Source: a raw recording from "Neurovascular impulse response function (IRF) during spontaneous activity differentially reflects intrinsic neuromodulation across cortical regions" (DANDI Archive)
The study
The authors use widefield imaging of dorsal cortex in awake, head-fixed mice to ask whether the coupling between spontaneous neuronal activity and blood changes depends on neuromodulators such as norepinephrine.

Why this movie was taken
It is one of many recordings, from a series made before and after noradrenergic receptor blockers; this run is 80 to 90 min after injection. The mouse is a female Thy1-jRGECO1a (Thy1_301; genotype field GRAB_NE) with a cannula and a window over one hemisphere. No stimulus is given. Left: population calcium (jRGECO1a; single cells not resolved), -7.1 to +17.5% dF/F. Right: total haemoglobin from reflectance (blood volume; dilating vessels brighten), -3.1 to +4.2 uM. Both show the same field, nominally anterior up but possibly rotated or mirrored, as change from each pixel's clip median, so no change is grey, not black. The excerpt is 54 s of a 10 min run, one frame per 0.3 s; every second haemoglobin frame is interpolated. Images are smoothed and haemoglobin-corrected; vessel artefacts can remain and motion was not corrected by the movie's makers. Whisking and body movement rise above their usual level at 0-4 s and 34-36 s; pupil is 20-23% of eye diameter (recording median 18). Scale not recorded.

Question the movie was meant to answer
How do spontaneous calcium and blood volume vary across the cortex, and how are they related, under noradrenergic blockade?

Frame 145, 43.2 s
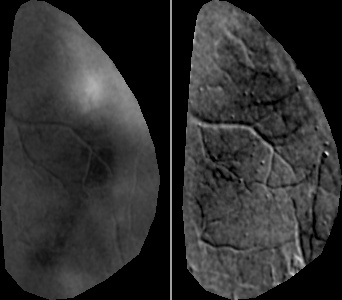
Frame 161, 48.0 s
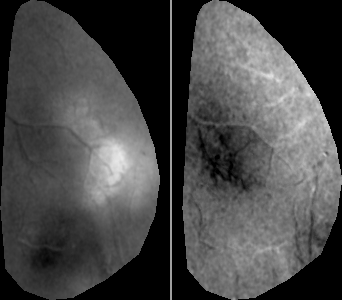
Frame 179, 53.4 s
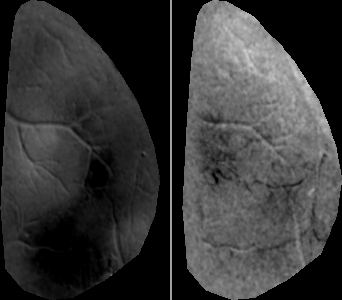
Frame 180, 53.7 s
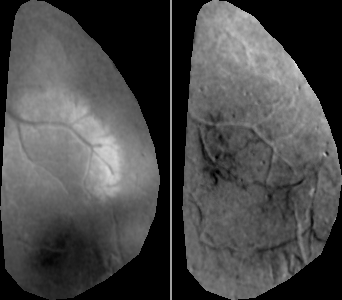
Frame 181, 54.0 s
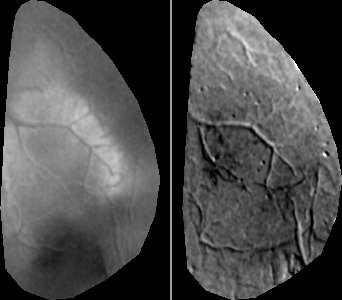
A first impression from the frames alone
A rounded pool of low blood volume forms in the medial territory without a matching calcium silence. Seen: from about 43 s a rounded area, tissue as well as arteries, falls below the rest of the field, is deepest at 46.2 s and is still visible at 50.7 s, while anterior and lateral tissue gains volume. Calcium there is near or modestly above its median at 44.7 and 46.2 s. It overlaps the region of the 3.0 and 35 s medial bursts. No comparable pool appears 8-14 s after the first burst, when the medial arteries are instead dilated. Inference: a late undershoot of the 35 s or 39.6 s activity, active local constriction, or flow diverted to dilating neighbouring branches. Noradrenergic constriction is less likely if the blockade is effective.

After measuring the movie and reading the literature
Local blood-volume dip in medial mouse cortex
In one recording a patch of medial mouse cortex lost blood volume for about ten seconds; nerve-cell activity there was ordinary when the dip began and only became low near its deepest point, so the dip is best read as slow spontaneous blood-volume fluctuation, with its cause untested.

What cannot be tested comes first. Cause would need oxy- and deoxyhaemoglobin, flow, vessel diameter, an NE signal and the full 10 min run; none is supplied. Two tests that could be run went against tidy explanations: absolute medial calcium does not predict absolute medial volume in this clip (r=0.05), the only one of seven panels without such a relation, and medial and lateral volume are not generally reciprocal (negative in 2 of 7 panels, +0.25 here).

Seen: one compact medial pool, about 12% of the exposed cortex, falls below the rest of the field from about 43 s, 2.4 uM below it at 46.8 s. Tissue and arteries fall alike. The late contrast owes much to lateral filling (+2.26 uM in 5 s, against -0.94 medially).

Is calcium silent? During the descent, no: it sits at the 48th-49th percentile of the clip, so the first reader was right about the onset. Later, yes in part: at 48 s it is at the 9th percentile, and the 2nd relative to the field. The reader's two frames were favourable ones. Linear responses predict at most about a third of the dip, and a similar relative low at 18 s accompanied raised volume.

Volume had been declining since about 14 s; the 34.8 s burst lifted it for about 5 s before it fell further. An equal burst at 2.7 s led to lasting dilation. Undershoot after bursts is not a rule: 4 of 7 bursts.

A near-identical pool occurs in 1 of 5 other movies, rec_16137859, a second blocked mouse, where volume does follow calcium (r=0.83). The same mouse before injection has no comparable trough (-0.16 uM), but all its blood-volume fluctuations were small and it was more aroused and moving, so the drug cannot be credited.

Could processing produce it? Median subtraction sets zero by a clip whose first 20 s were high, so 'below' is relative; it cannot create a pool that changes within seconds. Field subtraction exaggerates contrast while lateral cortex fills, but the absolute fall is also present. Half the haemoglobin frames are interpolated, which does not matter at this time scale. An optical change common to both wavelengths is not excluded; its compact shape and a look-alike in another mouse argue against it. The 54 s excerpt limits statistics.

Best reading, about 50%: slow spontaneous fluctuation plus post-burst fall-back, with contrast enlarged by neighbours and late low activity. Nearest opened work is the nNOS-dependent blood-volume undershoot, at a shorter delay. The source paper was not available. One event and one look-alike: modest interest.

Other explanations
1. Active constriction after the burst (NPY or type-I nNOS neurons), about 15%. For: volume falls below pre-burst level by about 0.8 uM absolute, 1.2 uM relative; ordinary calcium at onset; type-I nNOS neurons are needed for mouse post-stimulus undershoot. Against: an equal burst at 2.7 s had none; published timing is 2-4 s; decline predates the burst. Untested: no cell-type data.
2. Flow diverted to neighbours, or surround inhibition, about 15%. For: lateral volume rises 1.1-2.3 uM before the deepest medial trough in 4 of 4 blocked clips, though choosing relative troughs favours this. Against: medial and lateral raw volume are positively correlated in 5 of 7 panels, including this one (+0.25), and negative only in rec_16137859 (-0.24) and rec_16137809 (-0.07); the pool is about 1 uM below the rest at 43-44 s while the rest is still below its median. Untested: no flow data.
3. Pure reflection of low local calcium, about 8%. Against: late onset of the calcium low; underprediction 3- to 13-fold.
4. Sleep- or drowsiness-like large vascular oscillation as the state behind the fluctuation, about 5% as a separate cause and compatible with the main reading. Small pupil and stillness fit; no EEG.
5. Noradrenergic constriction despite blockade, about 3%: not testable without an NE channel.
6. Illumination, focus or processing artefact, about 4%: see full report.

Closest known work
Nearest opened: PMC12604857 (passages), post-stimulus undershoot of mouse cortical blood volume (-2.2 uM), lost after type-I nNOS ablation. Same: volume below baseline after activation. Differs: 2-4 s after 0.1 s whisker stimulation; here 11-15 s after a spontaneous burst, after 1 of 2 equal bursts.
PMC4748280 (passages): focal negative optical response beside activated cat visual cortex, reduced flow, mixed inhibition and excitation. Differs: electrically evoked, cat.
PMC4922613 (passages): awake-mouse haemodynamics as a large global and smaller local component. Differs: no focal spontaneous pools in the passages read.
PMC7758068 (passages): large blood-volume oscillations in sleeping head-fixed mice. Differs: sleep was scored; here there is no EEG.
PMC8282088 and PMC9941497, passages: slow oxygenation fluctuations; slow arteriole oscillations in NREM sleep. Differ in signal.
PMC9235295, PMC10592480, PMC12017770: abstracts only.
Left as new: only the shape and place of one pool, with one look-alike in a second mouse.

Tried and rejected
Reciprocal medial-lateral pattern, held in my first draft: raw medial-lateral correlation is negative in only 2 of 7 panels (-0.24, -0.07) and +0.25 here; withdrawn as a general claim.
Local calcium quiet as sufficient cause, leaned on in my first draft: weakened by ordinary calcium at onset and by r=0.05 for absolute signals here.
Post-burst undershoot as a rule: 7 large medial bursts in the 3 blocked clips examined had 15 s of following data; relative volume at +11-15 s was +1.06, -1.68, -0.37, -1.11, +0.71, +0.30, -0.15 uM, negative in 4 of 7 with overlapping bursts. Not supported; rec_16137832 not included.
Pool-specific calcium fit trained before 40 s: predicted +1.96 against -1.89 uM; dominated by one burst, not trusted.
Vessel-relief motion: r=-0.13. Scaled whole-field change: residual -1.93 uM against an earlier SD of 0.54.
Many automatic negatives lie at window edges or along vessels and were not counted.
Percentiles and circular shifts within a 54 s autocorrelated clip are weak statistics.

